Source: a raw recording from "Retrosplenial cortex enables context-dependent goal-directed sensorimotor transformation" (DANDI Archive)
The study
Thirsty head-fixed mice learn to lick for water within 1 s of a 3 ms single-whisker deflection, but only during one of two background noises, which alternate every 20 trials; licking after a tone is always rewarded. The authors image left dorsal cortex to ask how context changes the flow of activity from sensation to movement.

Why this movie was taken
It is one of many recordings, from the calcium-insensitive control group. Awake female mouse PB197, widefield fluorescence through the skull; single cells are not resolved. The marker is inferred to be tdTomato (the genotype is not usable), so brightness changes reflect blood, movement or stray light, not calcium. One dF/F panel, black -2.5% to white +6.4%, relative to each pixel's 25th percentile, without haemodynamic, motion or bleaching correction. Anterior right, lateral up, midline along the bottom; the top right corner is outside the brain and can flicker. Pixels 27.8 µm. 200 frames, 0-29.85 s, each averaging 15 raw frames (0.15 s), lightly smoothed. Brown noise (whisker not rewarded): whisker deflections at 2.9 and 12.4 s, no-stimulus trial at 19.9 s; no lick response in any. Other movements are not listed.

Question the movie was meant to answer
Without a calcium indicator, does brightness change over the cortex, where and when, and is any change related to the whisker deflections?

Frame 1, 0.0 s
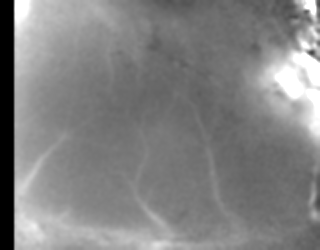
The left dorsal cortex of an awake mouse is filmed here through the skull, with neurons and blood vessels sharing every pixel. In expressing cells, tdTomato (inferred) fluoresces regardless of calcium, so spiking cannot brighten it directly. Haemoglobin absorbs excitation and emitted light, however, so when arterioles dilate and blood volume rises the tissue should dim, and when blood drains it should brighten. In other work, whisker deflection excites barrel cortex within tens of milliseconds, then secondary somatosensory and whisker motor areas, while the blood response takes about a second or more. The experiment asks whether deflections at 2.9 and 12.4 s, unrewarded in brown noise, leave any such slow trace, or whether movement and arousal dominate.

Before any stimulus, central cortex sits about 1 to 2% above its low baseline, with no focus over the somatosensory area. The signal is not even, though: the posterolateral corner is about 4% above baseline and the midline band about 3%. The surface vessels, probably veins draining medially to the sagittal sinus, stand out brighter than the tissue between them. These vessels probably hold less absorbing blood than at baseline, although a small brain shift would also outline them. The saturated anterolateral patch borders the non-brain corner, so stray light or facial movement explains it better than frontal cortex physiology.

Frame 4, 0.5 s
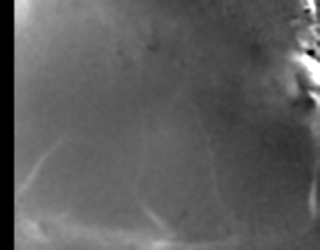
The whole dorsal cortex dims over this half second, well before the first whisker deflection, so the change is spontaneous. Central tissue loses about 0.7 percentage points, with no focus over barrel cortex. Frontal cortex loses more, and the anterolateral border loses most. The posterolateral corner holds until 0.3 s and then drops by about 1.4 points in one frame. Rising blood volume could contribute: if arousal or a movement dilated arterioles, added haemoglobin would absorb more light. All three medial veins also fade toward the surrounding tissue, as they would if they were refilling.

The timing makes me cautious. The anterolateral patch collapses as the cortex dims, fastest between 0.2 and 0.3 s, and the late drop at the opposite edge is too quick for blood. A moving face or paw that changed the scattered light could explain the border, and a slight shift of the brain the opposite corner. Stray light would be a larger fraction of the signal over dark, blood-filled vessels, so my earlier suggestion that the bright veins held less blood is now less secure. Stray light, displacement and blood probably all contribute.

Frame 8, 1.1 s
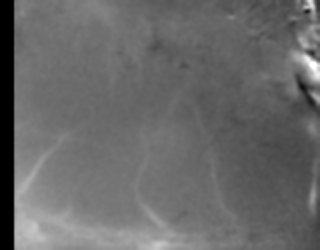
The cortex shows no sustained regional response here. Its brightness instead seesaws between frames, too fast for arterioles to be filling and emptying it. At 0.6 and 0.9 s the posterolateral edge darkens while the medial veins stand out, with the midline brightest at 0.9 s. At 0.8 s the edge recovers and the veins fade, and by 1.1 s the field is nearly even again, with frontal tissue slightly brighter than at 0.5 s.

Opposite changes at the lateral edge and midline, with veins sharpening together, suggest the brain rocking or shifting slightly under the skull, or changing illumination. Breathing or whisking could drive this, but two swings cannot establish a rhythm. The anterolateral border also darkens from 0.6 to 0.9 s and partly recovers, consistent with facial movement.

The veins' reappearance within 0.15 s weakens my earlier suggestion that they were refilling. Barrel cortex shows no focus, and the whisker has not yet been deflected, so these swings are background against which any evoked change must be judged.

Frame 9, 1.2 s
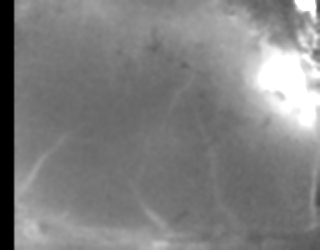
The mouse has probably moved its face or a forepaw, throwing light onto the anterolateral border; frontal cortex itself is unlikely to have responded. Within one 0.15 s frame the border goes from a narrow bright and dark edge to a patch saturated above +6.4%, with a halo fading smoothly into frontal and lateral cortex. Blood draining from tissue would take longer, and tdTomato cannot report a burst of spiking. The halo also grades with distance from the non-brain corner rather than following a cortical area or vessel territory.

Farther back, the cortex brightens only slightly and the posterior vein hardly changes, so this is not a cortex-wide blood event. The anterior midline darkens a little, which may mean that the brain also shifted slightly.

The patch resembles the one at 0.0 s, supporting recurrent movement or stray light. With the first deflection still 1.7 s away, similar frontal flashes after it could be mistaken for motor cortex activity.

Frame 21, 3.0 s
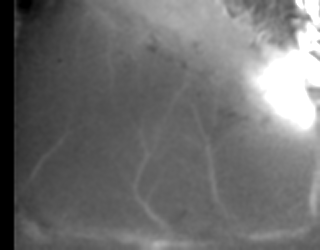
The cortical arteries probably lose some blood early in this interval and the mouse then begins a larger movement, both before the whisker deflection at 2.9 s. From 1.4 to 1.8 s a thin bright line stands out in central lateral cortex, running medially as a middle cerebral artery branch would, while all three medial veins fade, the middle and anterior ones nearly into the tissue. The veins brighten again by 2.4 to 2.6 s, about 1 s after the arterial line peaks. Blood leaving the arteries first, then clearer blood reaching the veins, would give that order, though a small displacement remains possible.

The anterolateral patch stays saturated from 1.2 to 2.4 s and shrinks only slowly, so the mouse may have held a changed face or paw posture. By 2.7 s the patch has swollen, most of the cortex has dimmed by about half a percentage point, most at the posterolateral edge, and the anterior midline has begun to brighten. Opposite changes at opposite borders fit a shift of the brain or of stray light better than vessels dilating everywhere.

At 3.0 s the posterolateral edge is darker still, continuing the earlier trend, so the strongest changes here began before the deflection. No separate focus appears over barrel cortex, as expected: tdTomato cannot report the rapid spiking, and 0.1 s is too early for the blood response.

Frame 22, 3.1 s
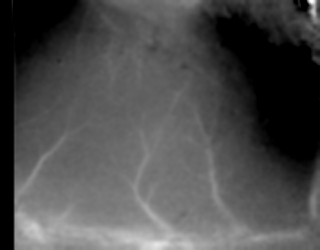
The mouse probably moves abruptly here, and the brain or the light reaching it shifts with that movement. Within one frame, the anterolateral border swings from above +6.4% to below -2.5%, a fall of at least 8.9 percentage points that spreads over lateral frontal cortex, and the non-brain texture changes more than at any earlier step. Arterioles could not fill tissue that far in 0.15 s, and the loss crosses cortical areas as a smooth gradient. The posterolateral corner also blackens, while central cortex, the midline and all the medial veins brighten.

The veins brighten along their length without clear paired bright and dark edges, so a tilt or a change in depth fits better than a sideways slide. My 0.5 s idea that stray light outlines them would now require light to rise medially as it collapsed anterolaterally.

The deflection came about 0.2 s earlier. In another recording of this mouse a similar border collapse, with a bright midline, follows a rewarded deflection and a tone within about 0.3 s as the mouse goes on to lick, so a stimulus-triggered movement is possible here. No lick was recorded, however, the movement seemed to begin beforehand, and one trial cannot separate these. Barrel cortex shows no focus of its own.

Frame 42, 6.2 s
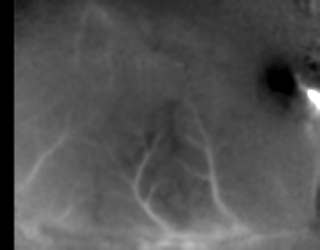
The mouse probably sustains its movement until about 5 s, and as it ends the cortex shows the first pattern that looks vascular. From 3.3 to 5.1 s a scalloped dark arc lies across lateral and frontal cortex, ignoring area borders, while the midline, veins and central tissue brighten to a peak at 3.8 s. Barrel cortex stays outside the dark arc: it rises with the rest by nearly 3 percentage points to 3.8 s, then falls with it to about -1.3% at 5.1 s. Against its surroundings it is a few tenths of a point brighter, the opposite of a local gain of blood, although the steep gradient makes that comparison rough. By 5.1 s everything has dimmed, with dark lines beside fading veins, suggesting some sideways shift.

By 5.7 s the lateral cortex has largely recovered, but tissue between the middle and anterior veins stays dark, with fine dark branches, and remains so at 6.2 s as the veins brighten again. Dilated arterioles adding haemoglobin would explain this. The site may be limb sensorimotor cortex, whose arteries dilate selectively during locomotion in other work (PMC7556878). Residual displacement could contribute, but this persistence and branching favour blood. Its medial position argues against a whisker-evoked source.

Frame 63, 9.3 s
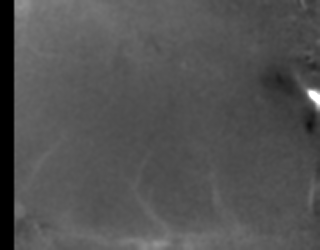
The cortical arteries probably dilate here after the movement, then relax, and the cortex returns close to its resting state. At 6.6 s the veins, midline and tissue brighten together. By 7.2 s a sharp dark tree runs from lateral cortex down between the middle and anterior veins, with fainter dark branches farther posterolaterally. These vessels taper medially, as middle cerebral artery branches do, and darken without a matching bright edge, so added haemoglobin fits better than sideways displacement. I read the 6.2 s darkening as limb cortex filling, but it now looks partly like this arterial tree.

Bright veins beside dark arteries suggest that extra flow was washing out deoxyhaemoglobin, if absorption of tdTomato's red emission dominates, though a depth change remains possible. The cortex dims by 7.8 s, then tissue and veins even out by 9.3 s while the anterolateral shadow slowly fades.

The arterial darkening is clearest about 4 s after a 3 ms deflection and spans a wide territory, favouring movement or arousal over a whisker-evoked response.

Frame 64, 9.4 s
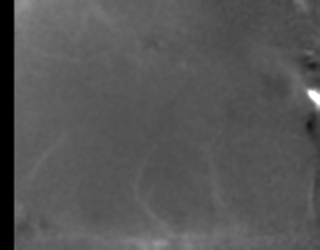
The cortex stays near its resting state over this 0.15 s, with no new vascular response. Tissue brightness over the somatosensory and medial areas barely changes, and the dark arterial tree seen at 7.2 s does not return. The medial veins keep their positions and their faint contrast, so blood is neither clearly draining nor refilling.

The main change is at the anterolateral border, where the shadow over lateral frontal cortex weakens and a faint bright fringe spreads beside the non-brain corner. A step this quick and this close to the border probably comes from a small face movement or stray light, since blood volume would rarely change so sharply there.

The first deflection is 6.5 s past and the second is 3 s away, so this change is not evoked by either. It shows that frontal brightness near the border can shift without a stimulus even when the rest of the cortex is quiet.

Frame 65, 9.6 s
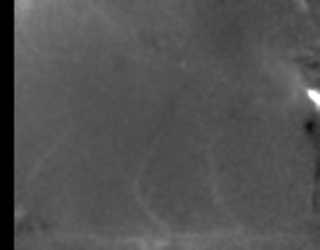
The cortex remains at rest, and no vascular response develops over this 0.15 s. Tissue over the somatosensory and medial areas dims evenly by about 0.2 percentage points, cancelling the equally small gain of the previous step, and no arterial branches darken. The medial veins hold their faint contrast. An even step that reverses within two frames is too quick for blood and sets the size of the background variation, perhaps from slight brain motion or illumination.

The clearest change is again at the anterolateral border, where the faint bright fringe strengthens and spreads a little over frontal cortex while the small oval shadow beside it disappears. Local blood volume would probably not clear that fast, so a small face movement or stray light remains the likelier cause. With the second deflection still 2.8 s away, the quiet barrel cortex offers a useful baseline, whereas the frontal border is still drifting without a stimulus.

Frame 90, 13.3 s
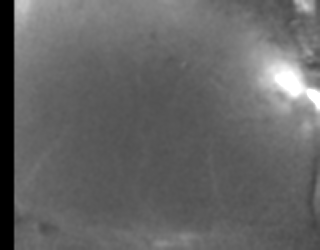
The mouse probably shifts its face or a forepaw again before the second deflection, and the cortex then shows no clear whisker-evoked response. Lateral frontal cortex darkens at the border by 10.2 s, then brightens through 11.4 s to a saturated patch by 12.2 s, 0.2 s before the deflection. The patch then shrinks slightly and holds, as after 1.2 s, suggesting another maintained posture or stray light.

The medial veins stand out at 10.2 s, then fade, the middle one almost completely, by 12.2 s. Refilling could take that long, but dark border with bright veins and bright patch with faded veins also occurred around 3.1 and 1.8 s, so a small change in brain depth may link them.

Barrel cortex has no separate focus at 12.8 or 13.3 s, and central tissue brightens slightly where added blood would dim it. At 0.9 s a blood response could still be building. The large border collapse after the first deflection is not seen here, weakening my 3.1 s touch-evoked alternative.

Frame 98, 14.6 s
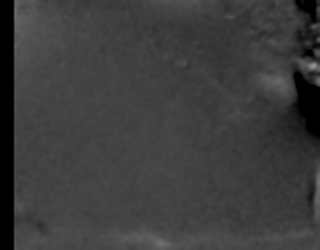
The cortex shows no focal blood response to the second deflection, although 0.9 to 2.2 s afterwards is when one would be expected. Barrel cortex never darkens separately from its surroundings. Instead, the three medial veins and the midline brighten unevenly until 14.1 s, with the posterolateral edge also brightening, while the frontal patch holds. Outflow of better-oxygenated blood could brighten veins at this pace, but a slight change in brain depth could too.

The mouse then probably moves. At 14.3 s tissue dims by about half a percentage point and all three veins nearly vanish while the patch is still saturated. The veins partly return at 14.4 s as the patch falls to about half, and by 14.6 s the border beside the non-brain corner is black, the whole cortex has dimmed and the veins have gone again. Such a flicker favours brain movement over venous refilling, and it starts before the light at the border changes. The veins brightened beside a bright patch and faded as the border blackened, so the link I proposed at 13.3 s does not hold generally.

This collapse comes about 2 s after the deflection, against 0.2 s in the first trial, which argues against a time-locked, touch-evoked twitch.

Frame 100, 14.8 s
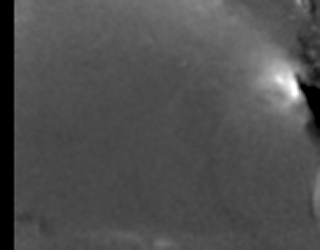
The mouse is probably still moving its face or a forepaw, and light scattered from it returns to the lateral frontal border. The remaining bright area there fades slightly further at 14.7 s, then flashes to saturation within one 0.15 s frame. Its halo runs along the lateral edge of the cortex across area borders. Blood could not drain that fast, and tdTomato cannot report spiking.

The cortex had already begun to brighten at 14.7 s, mostly laterally and posteriorly, so the flash alone does not explain that recovery. A partial reversal of the 14.6 s dimming within 0.3 s argues that this part was movement or light, not added blood.

The medial veins stay almost invisible although the tissue and border recover. This weakens changing light as the reason they vanished, leaving brain displacement or, less likely, a rapid blood change. At 2.4 s after the deflection, barrel cortex still shows no separate dark focus.

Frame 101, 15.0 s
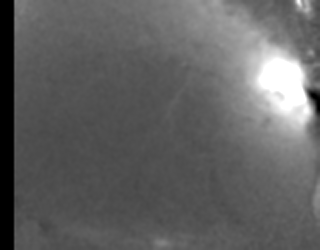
The mouse probably continues the face or forepaw movement that began before 14.8 s, and still more light reaches lateral frontal cortex. Within 0.15 s the border flash grows into a broad patch above +6.4%, with a halo grading smoothly into frontal and lateral cortex. The dark wedge outside the brain shrinks at the same time, so the source cannot be only cortical blood or tdTomato-expressing neurons. Small dark marks persist within the glow, probably vessels or skull features that light does not brighten equally.

Farther back, the cortex brightens only slightly, and the middle and anterior veins stay very slightly darker than the tissue. This supports my view that scattered light alone does not control their contrast.

A faint, thin bright line is now visible in central lateral cortex, close to the arterial tree seen at 7.2 s, after rising gradually out of the background since about 14.6 s. A constricting artery could brighten this way, and the gradual rise alongside darkening veins makes blood more plausible, but slight displacement remains possible. Barrel cortex still has no separate focus 2.6 s after the deflection.

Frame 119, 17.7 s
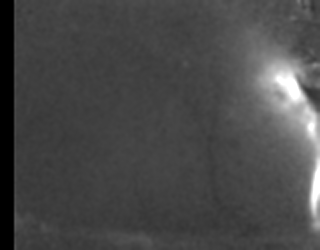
The cortex probably refills slowly with blood here, after a brief arterial narrowing that follows the movement around 14.4 to 15.0 s. The bright line seen at 15.0 s is strongest at 15.3 s, with fainter bright branches farther posterolaterally, while all three medial veins turn darker than the tissue, the reverse of the 7.2 s pattern. Less blood in the arteries would brighten them, and slower flow would leave more deoxyhaemoglobin in the veins.

Both signs then reverse. The line fades by about 16.7 s, and from 16.1 s all three veins stand brighter than the tissue, about 1 s after the arterial peak, so by then the bright path reaching the midline is the middle vein. The veins fade from 17.1 s, and the anterior one is dark again by 17.7 s. Arteries leading veins suits blood moving through better than a single brain shift, although displacement may contribute.

Tissue is brightest between 15.5 and 16.1 s, then dims evenly to 17.7 s by about one percentage point. A flash at 16.8 s saturates the frontal border without interrupting that dimming, so light scattered from there cannot be its main cause. The even spread suggests arousal- or movement-linked vasodilation, although illumination drift remains possible. Barrel cortex shows no separate focus 3 to 5 s after the deflection.

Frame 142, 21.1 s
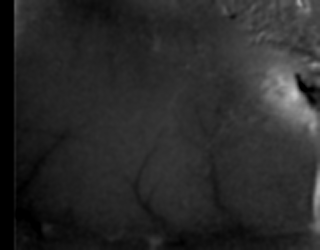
Venous blood probably darkens here slowly and unevenly, before a new movement dims the whole cortex. The anterior vein is already darker than the tissue at 17.7 s and the middle vein joins it by 17.9 s. The anterior one then fades for a time around 19 s while the middle one stays dark, and the posterior vein is clearly dark by about 20 s. This builds over roughly 3 s while the tissue wanders by only a few tenths of a percentage point. Veins filling with more, or less oxygenated, blood would do this, the reverse of the pattern at 7.2 s, and their different timing argues against one simple tilt of the brain.

The last 0.3 s is different. Tissue falls by about 0.8 percentage points, the veins and the midline over the sagittal sinus darken together, lateral cortex darkens unevenly and the non-brain texture shifts, so movement or a depth change probably adds to it. Border flashes come and go near 18.2 and 19.4 s without setting vein contrast.

The no-stimulus trial began at 19.9 s, with no whisker deflection since 12.4 s. Slow, vascular-like changes therefore occur without whisker input, and barrel cortex still shows no separate focus.

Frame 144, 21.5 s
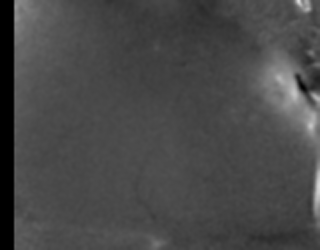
The brain probably settles back after the movement that peaked near 21.1 s, since the cortex recovers faster than blood is likely to drain. Tissue brightens by roughly one percentage point within 0.3 s, while the dark sagittal sinus region and all three medial veins fade together towards the surrounding tissue. The anterior vein is nearly gone by 21.3 s and the middle one persists longest, faintly, at 21.5 s, as a small change in tilt or depth might produce. The non-brain texture also smooths, which supports movement.

The anterolateral patch dims at 21.3 s while the rest of the cortex is already brightening, then partly returns, so light scattered from there does not drive the recovery.

My 21.1 s venous-filling explanation now looks overstated: movement probably made most of the late darkening, although the slower start could still include blood. No whisker was deflected, and barrel cortex shows no separate focus.

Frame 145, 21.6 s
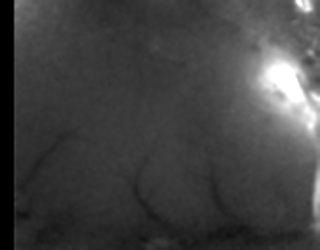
The mouse probably moves its face or a forepaw again, and the brain shifts with it, so the settling I described at 21.5 s was only a pause. Within 0.15 s the patch over lateral frontal cortex jumps above +6.4%. The dark slit in the non-brain corner brightens with it, so tissue blood or tdTomato alone cannot be the source.

Meanwhile, central and medial cortex dims by about half a percentage point, and all three medial veins and the sagittal sinus region darken together. Venous blood would rarely fill, empty and refill this fast, which further weakens my 21.1 s filling explanation. Added stray light should brighten dark vessels most, yet they darken. A tilt or depth change fits better, since the veins lack paired bright edges and the response is roughly the reverse of that at 3.1 s.

This happens 1.7 s into the no-stimulus trial, so even large, abrupt changes need no whisker deflection. Barrel cortex shows no separate focus.

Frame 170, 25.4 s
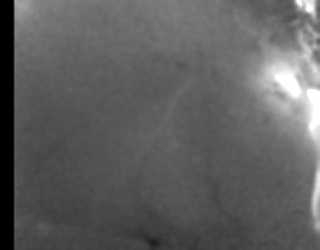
The brain dips once more with the movement, and the cortical arteries then probably narrow and refill, the reverse of the dilation read at 7.2 s. At 21.8 s tissue and midline darken by a further 0.8 to 1.2 percentage points and rebound by more than one point in the next frame, too fast for blood. By 22.2 s a bright line crosses central lateral cortex while all three medial veins are strongly dark, with side branches. Less blood in the arteries would brighten them, and slower flow would leave more deoxyhaemoglobin in the veins.

By 22.8 s the veins are fading, and by 23.4 s the tissue has brightened by nearly two percentage points since 22.2 s, as falling blood volume would allow. In other work, apparent GFP fluorescence also rises by about 1% at locomotion onset, consistent with vasoconstriction (PMC12119086). From about 23.1 to 24 s the middle and anterior veins themselves become brighter than the tissue and join the tree, about 1 s after the arterial line peaks, while the posterior vein only loses its darkness. Tree, veins and tissue then dim through 24.9 s, suggesting refilling.

The lines outlast swings of the border patch, which shrinks near 22.7 s and regrows. My 21.6 s displacement reading therefore undersold blood, although a depth change may still add contrast. No whisker was deflected, and barrel cortex shows no separate focus.

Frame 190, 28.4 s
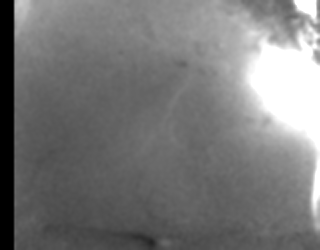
The cortical arteries stay slightly bright and the middle vein slightly dark here, so the vascular state changes little while the mouse makes a new face or forepaw movement. The bright tree softens a little until about 26.9 s, then its lateral trunk and branches show more clearly by 27.9 s, but its contrast changes by no more than about 0.1 percentage points. The middle vein remains faintly darker than the tissue throughout, most clearly from 27.2 to 27.5 s. Arteries that have only partly refilled, with slow venous flow, could hold this pattern, though displacement remains possible.

Tissue rises slightly by 26.0 s, settles back by 27.3 s and brightens by about half a percentage point by 27.9 s. The posterolateral edge keeps rising to 28.4 s, which suggests a changing posture or light more than blood.

The frontal border patch nearly collapses at 26.4 s, saturates by 27.5 s and grows hugely by 28.4 s while the tree barely changes, so scattered light alone does not set it. A dark line and adjacent bright spot near the sagittal sinus suggest a small shift.

No whisker has been deflected for 16 s, and barrel cortex shows no separate focus.

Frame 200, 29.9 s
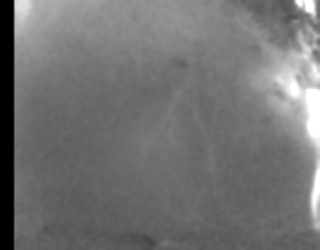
The cortical vessels keep changing here without whisker input, probably through altered blood content combined with brain motion. At 28.7 to 28.8 s the tissue dims slightly and the middle and anterior veins darken faintly, then mostly fade as tissue recovers by 29.4 s. A thin bright branch now runs medially from the arterial trunk and persists to 29.9 s. Its medial part follows the anterior vein, which was dark 0.6 s earlier and is now brighter than the tissue, so a vein losing deoxyhaemoglobin is likely there, with a narrowed artery or a small depth change as alternatives.

The mouse probably moves its face or forepaw twice, since the frontal patch shrinks abruptly by 28.7 s, holds, then largely collapses by 29.9 s. The tree outlasts that collapse, which again separates it from scattered light.

Across these three trials, brightness changes without a calcium indicator, most strongly at the frontal border and along vessels. Neither deflection left a distinct barrel-cortex focus, although in the first trial a large movement swept over the same tissue.

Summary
In this awake mouse, dorsal cortex changes brightness without a calcium indicator, probably because haemoglobin, brain movement and stray light all alter the tdTomato (inferred) signal. Fast changes dominate. The anterolateral border flashes or collapses within 0.15 s at 1.2, 3.1, 14.8 and 21.6 s, too fast for blood, so a face or forepaw movement is likelier. At 3.1 s all three medial veins and the midline brighten as the border and posterolateral corner blacken, which fits a brain shift; the brightening peaks at 3.8 s and everything has dimmed by 5.1 s.

Slower changes look more vascular. After that movement, a dark tree resembling middle cerebral artery branches is clearest at 7.2 s, beside bright veins, and fades by 9.3 s, probably dilation then relaxation. The reverse, a bright tree with fading or dark veins, appears around 1.5, 15.3 and 22.3 s, and each time veins brighten about 1 to 1.5 s later. The veins also darken one after another from 17.7 s, darken together at 21.1 s, partly recover, and darken again at 21.6 s. A faint bright tree persists to 29.9 s. Arterial narrowing is plausible but unproven.

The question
Partly answered. Brightness clearly changes, most at the anterolateral border, then along medial veins, midline and a lateral arterial tree, by many percent at the border, by about one percent in quiet tissue and by up to about 5 points during the movement at 3 to 5 s. Neither deflection produced a separate barrel-cortex focus. The second trial shows this best: from 13.5 to 14.3 s, when a blood response is expected, barrel cortex differs from its surroundings by less than 0.1 percentage points, within its background variation. The same kind of local comparison finds a rise of nearly one point in secondary somatosensory cortex just after each deflection in a calcium-indicator mouse, although that tests calcium, not blood. In the first trial barrel cortex stays on scale but swings with its neighbours, and it never darkens more than they do; movement makes that trial inconclusive. Similar large changes at 21.1 to 23.4 s, without deflection, argue that whisker input is unnecessary. Two deflections cannot exclude a small response.

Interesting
1. Arteries and veins change in opposite directions, and the bright arterial tree leads bright veins by about 1 to 1.5 s in three episodes, each starting within about 0.5 s of an apparent movement. Brief arterial narrowing may reduce blood first in arteries and then in veins. Confidence is moderate to low, since depth changes could contribute. Two-wavelength reflectance and two-photon vessel diameters would test this.

2. The anterior, middle and posterior veins darken at different times over about 3 s before the abrupt movement at 21.1 s, without whisker input. An arousal-linked vascular change could precede movement, although border flashes at 18.2 and 19.4 s may be smaller movements, and the late part is probably displacement. Confidence is low. Pupil, heart rate and face video, aligned to many movement onsets, would test the order.

3. All three medial veins sometimes change together within 0.15 s, brightening at 3.1 s and darkening at 21.6 s. Body movement may shift the brain or squeeze its veins; in other work, large draining veins lose haemoglobin soon after locomotion starts, before arteries fill, and body movement moves the brain and changes intracranial pressure (PMC11931294). Another recording of this mouse shows the same bright midline and veins with licking. Confidence is moderate for displacement, low for venous emptying. Body video with skull-referenced two-photon tracking and intracranial pressure recording could separate them.

